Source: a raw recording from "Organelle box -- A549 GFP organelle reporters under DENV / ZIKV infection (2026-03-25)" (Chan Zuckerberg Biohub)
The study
Live human A549 lung adenocarcinoma cells, each well carrying one GFP-tagged organelle marker, were imaged in 3D every 6 h on a spinning-disk confocal in four conditions: two uninfected wells, a dengue well and a Zika well.

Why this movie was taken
It is one of 9 fields from dengue well C1 with the NPM1 marker, part of a collection for comparing organelles across conditions. Nobody chose it for what it shows, and it may be uneventful. Left: GFP-NPM1 (nucleolus marker), maximum projection that may not span the whole cell depth, gamma 0.7, fixed contrast, brightest parts can saturate. Right: label-free phase, one plane of a volume reconstructed from brightfield. 0.353 µm per pixel. Only 4 frames, at 0, 6, 12 and 18 h after the first; filming began a few hours after virus was added, dose not given. No channel reports which cells are infected. Cells can move, divide or detach unseen between frames. No correction for bleaching, drift or focus. Fields of one well may overlap and are not independent replicates.

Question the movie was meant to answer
Do the NPM1 signal, the nuclei or the cells' number and appearance change over 18 h in a dengue-exposed well, and if so, how?

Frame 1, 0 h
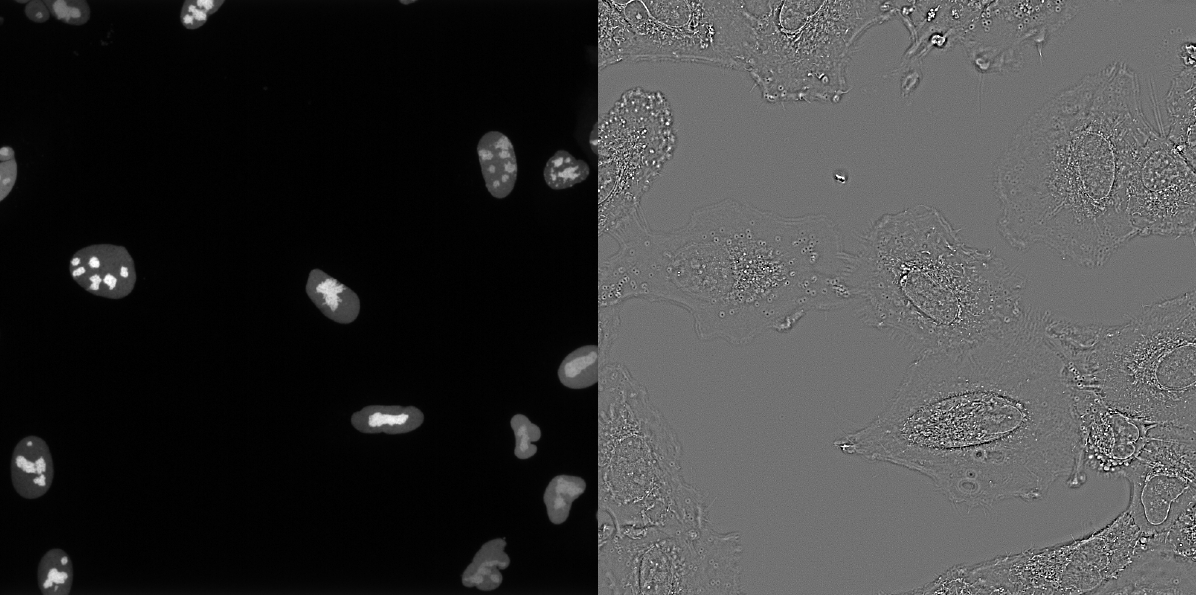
These A549 cells keep most of their NPM1 in the nucleolus, where ribosomal RNA is transcribed, processed and assembled with ribosomal proteins. NPM1 forms pentamers that bind RNA and proteins and help condense the outer granular component, while a mobile pool fills the nucleoplasm. When RNA polymerase I is inhibited, nucleoli in other cells shrink and round up and part of their granular-component protein dissolves into the nucleoplasm (PMC10723795), so NPM1 distribution reports nucleolar state. Dengue copies its RNA on cytoplasmic ER membranes, but its capsid protein can also enter nuclei and nucleoli (PMC8709865). The movie asks whether exposure alters nucleoli, nuclei or cell survival.

At this start, a few hours after virus addition, most cells look like attached interphase cells: they are flat, with broad lamellae and granular cytoplasm around the nucleus, and open substrate remains between them. NPM1 is concentrated in nucleoli over a dimmer nucleoplasm. Nucleoli range from several separate bodies to one lobed or elongated mass, as in the two central nuclei, whose irregular outlines argue against full nucleolar dispersal. About a third of nuclei partition NPM1 less strongly: their nucleoli are about half as bright, yet their nucleoplasm is brighter, roughly 1.4 times that of the others. Lower reporter expression alone would dim both, so this probably reflects another nucleolar or reporter state. Some of these nuclei are indented or lobed, others are smooth ovals; with no infection marker, neither trait can be assigned to dengue. One cell cut by the edge has weak cytoplasmic NPM1, perhaps after a recent division.

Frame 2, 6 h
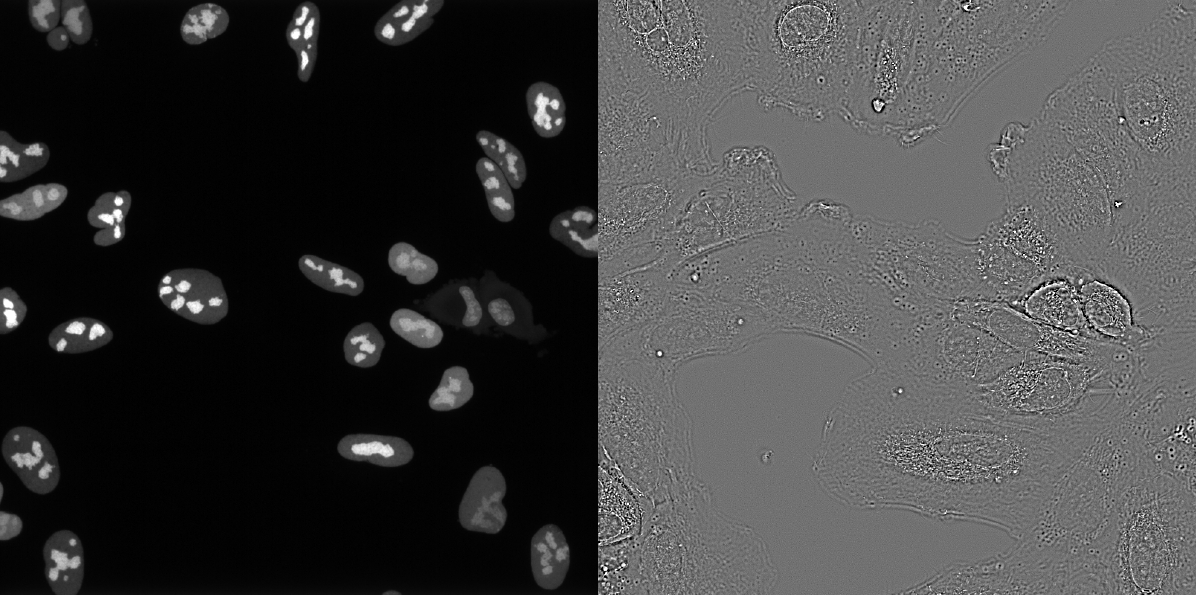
Two touching cells have probably just divided: they are compact in phase, with small nuclei (about 65–70 µm², against a typical 180 µm²) holding NPM1 in many faint patches and a weak NPM1 signal through the cytoplasm. In other dividing cells, nucleoli disassemble at mitosis and NPM1 disperses; daughters then reimport it and rebuild nucleoli from small prenucleolar bodies. These cells fit that stage, telophase to early G1, although the division fell between frames. Stress or infection could also spread NPM1, but the paired, matching state favours division.

Elsewhere nucleoli remain condensed and irregular, and the central nucleus with the bar-shaped nucleolus looks little changed, so there is no field-wide NPM1 dispersal. The weakly partitioning nuclei still make up about 30%. Nuclei in view rise from roughly 16 to nearly 30, and cells cover more of the substrate. Division alone would rarely nearly double A549 numbers in 6 h, so immigration probably contributes: new cells stand along the margins of the field, and the large cell with several separate nucleoli has moved about 33 µm into the gap. Other recognisable nuclei moved much less and in different directions, so a shift of the whole field is not the main cause. Neither widespread death nor growth arrest is evident.

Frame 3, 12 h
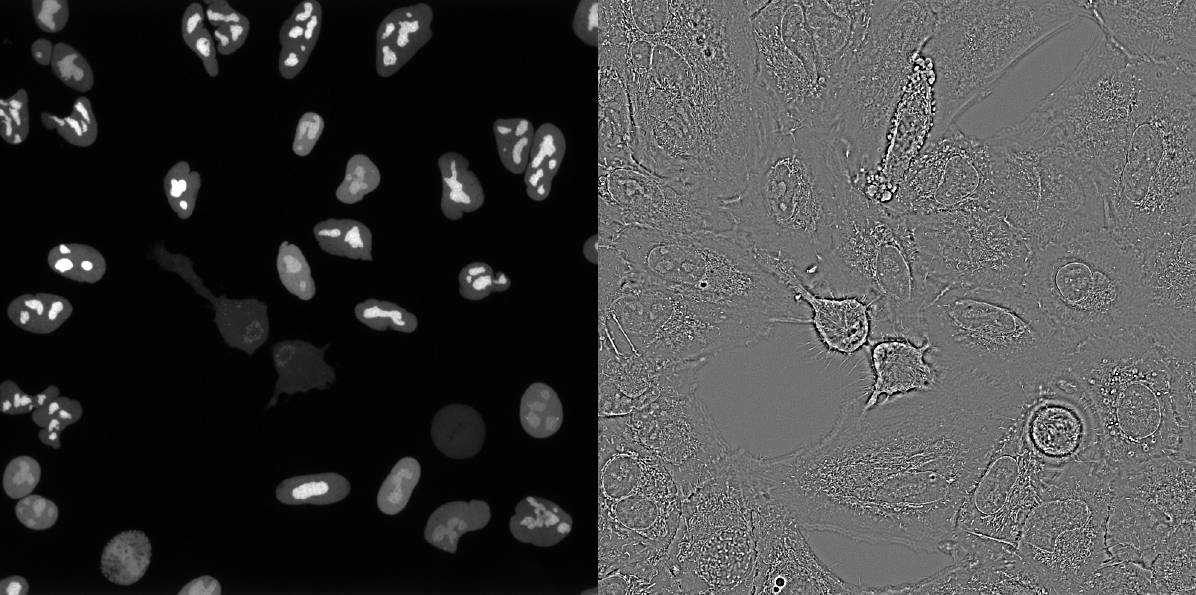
The culture keeps cycling, and NPM1 now shows several stages of nucleolar disassembly and recovery. One rounded cell has no nucleolus and spreads NPM1 almost evenly through its whole body, with a few faint dark streaks where chromosomes probably exclude it, as expected in mitosis. Two retracted neighbours hold NPM1 mainly in the cytoplasm, with fine granules around each small nuclear region and a few cytoplasmic specks. They are probably new daughters in telophase, earlier than the 6 h pair: in other cells, NPM1 coats the mitotic chromosomes (PMC4032110) and gathers in nucleolus-derived foci before reimport. Their mother was probably the large cell with several separate nucleoli, whose nucleus, the largest at 6 h, has gone from its place about 25 µm away. One large nucleus, mottled with many small dark spots and fading nucleoli, may be entering prophase.

No nucleus near the 6 h pair's site keeps their patchy, cytoplasm-leaking pattern, so those daughters, if still in view, have rebuilt nucleoli within 6 h. Interphase cells keep condensed, irregular nucleoli, including the bar-shaped one, so NPM1 loss is cell-specific and best explained by division. Nuclei rise to about 37 and cells fill more substrate; division and migration both probably contribute. A narrow, granular cell with bulging ends may be retracting or dying, but its nucleus still has nucleoli, of the weakly partitioning kind. Lobed nuclei persist; none of this can be assigned to dengue.

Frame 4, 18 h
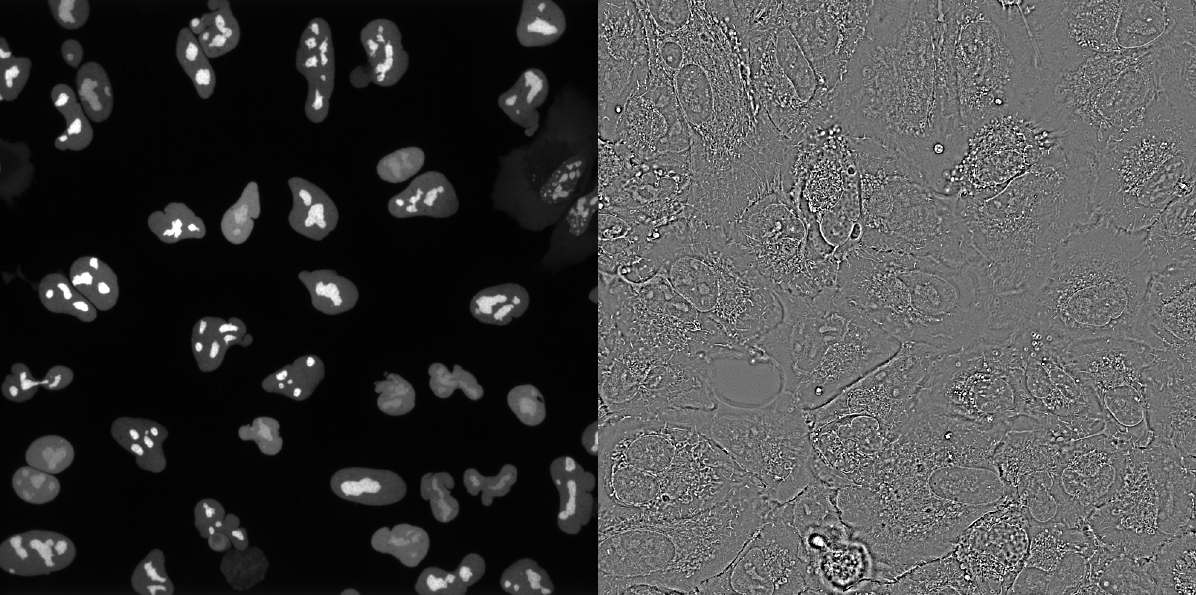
The culture is still proliferating, and cells leaving mitosis appear able to rebuild their nucleoli. Where the two retracted cells lay at 12 h, two neighbouring nuclei now hold several separate, bright NPM1 bodies. They are probably those daughters, which would mean that reimport and nucleolar regrowth took less than 6 h. At the field's edge, another pair has patchy nuclei and residual cytoplasmic NPM1, consistent with recent division, and a cell cut by the opposite edge also has NPM1 in its cytoplasm. Nuclei number in the mid-40s, and cells have nearly closed the open substrate.

Several small nuclei are deeply lobed, and they belong to the weakly partitioning class, with dim nucleoli over a relatively bright nucleoplasm. That class has not grown: it is still about 30% of nuclei, so what changed is the lobing, not the spread of NPM1 into more nuclei. Two matching pairs suggest daughters, perhaps including those of the earlier rounded cell, so faulty chromosome segregation or nuclear reassembly is possible; crowding, stress or infection could also contribute. A rounded, blebbed cell has weak, mottled NPM1 throughout and no nucleolus, with a refractile, NPM1-containing sphere beside it; it may be mitotic or dying.

Most interphase nucleoli, including the bar-shaped one, stay condensed. The nucleus around that bar now covers about a third more area than at 0 h, so it has grown or flattened without dividing. Over 18 h, this field shows neither general nucleolar dispersal nor mass death, but without infection labelling it cannot exclude dengue effects.

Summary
NPM1 helps condense the nucleolus's outer layer, where ribosomal subunits are assembled, and in other cells it disperses at mitosis and returns afterwards. Here most interphase A549 cells kept NPM1 in bright, irregular nucleoli throughout. At 6 h, two touching compact cells had patchy nuclear and faint cytoplasmic NPM1, probably as new daughters; by 12 h that pattern had gone. At 12 h, one rounded cell had NPM1 spread almost evenly with no nucleolus, consistent with mitosis, and two retracted neighbours, probably daughters of the large cell with several nucleoli, held it mostly in the cytoplasm. By 18 h, two nuclei at that site contained several bright nucleoli. If they are the same cells, nucleoli recovered in under 6 h. Another pair at the edge then had patchy nuclei and cytoplasmic NPM1.

About 30% of nuclei in every frame partitioned NPM1 weakly, with nucleoli half as bright and nucleoplasm about 1.5 times brighter. Visible nuclei rose from roughly 16 at 0 h to nearly 30, about 37 and the mid-40s, and cells closed most of the open substrate, by division and by migration into the field. Deeply lobed nuclei were more evident at 18 h, and one rounded, blebbed cell was mitotic or dying.

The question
The movie answers this partly. Within this field NPM1 disperses in a few cells, mostly in a pattern that fits division, while most nucleoli stay condensed in all four frames, and the weakly partitioning class keeps the same share. Lobed nuclei exist at 0 h but are more evident at 18 h. Nuclei nearly triple and cells become crowded, without mass death, though 6 h gaps could hide detached cells.

Nothing here is specific to dengue. Three uninfected fields show the same dividing pairs with cytoplasmic NPM1, the same weakly partitioning nuclei (5–45% of a frame) and lobed nuclei (about a quarter at 18 h). By one automated count nuclei rose 1.2- to 1.7-fold in those fields, 1.4- to 1.9-fold in two other dengue fields and nearly threefold here, so this field is unusual even for its own well, probably because cells moved in. Lobing also varied widely between dengue fields. Infection is unlabelled, dose is not given, no pre-exposure frame exists and a few fields cannot stand for a well, so a minority effect or slightly altered growth remains possible.

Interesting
1. Deeply lobed nuclei with weak NPM1 partition lie close together at 18 h, some as matching pairs. This combination is commoner here than in the three uninfected fields, but also than in two other dengue fields, so it is probably local, such as one clone; faulty mitosis, nuclear-envelope stress or infection remain possible. I am confident of the shapes but not the cause. Filming every 5–10 min with a chromatin marker, then staining for dengue envelope or NS3 protein and lamin, with uninfected controls, would separate these.

2. One small accessory nucleus, about 7 µm across, with its own outline in phase and its own small nucleolus, lies beside larger nuclei in all four frames. It probably carries ribosomal DNA, and it was there from the start. At 18 h a thin strand containing NPM1 joins two nuclear lobes near one edge, possibly a chromatin bridge. Both may be ordinary A549 instability; confidence is high for the small nucleus and moderate for the bridge, because projection can merge neighbours. DNA, lamin and centromere staining in 3D would test it.

3. The flat cell with one bar-shaped nucleolus shows no division over 18 h while neighbours apparently cycle, although its nuclear area grows by about a third and its total NPM1 signal by about 15%. It may be moving slowly through interphase, flattening, polyploid or senescent. Confidence is fairly high for its persistence and low for the reason. Longer tracking, DNA content, EdU, p21 and senescence-associated β-galactosidase would distinguish these.

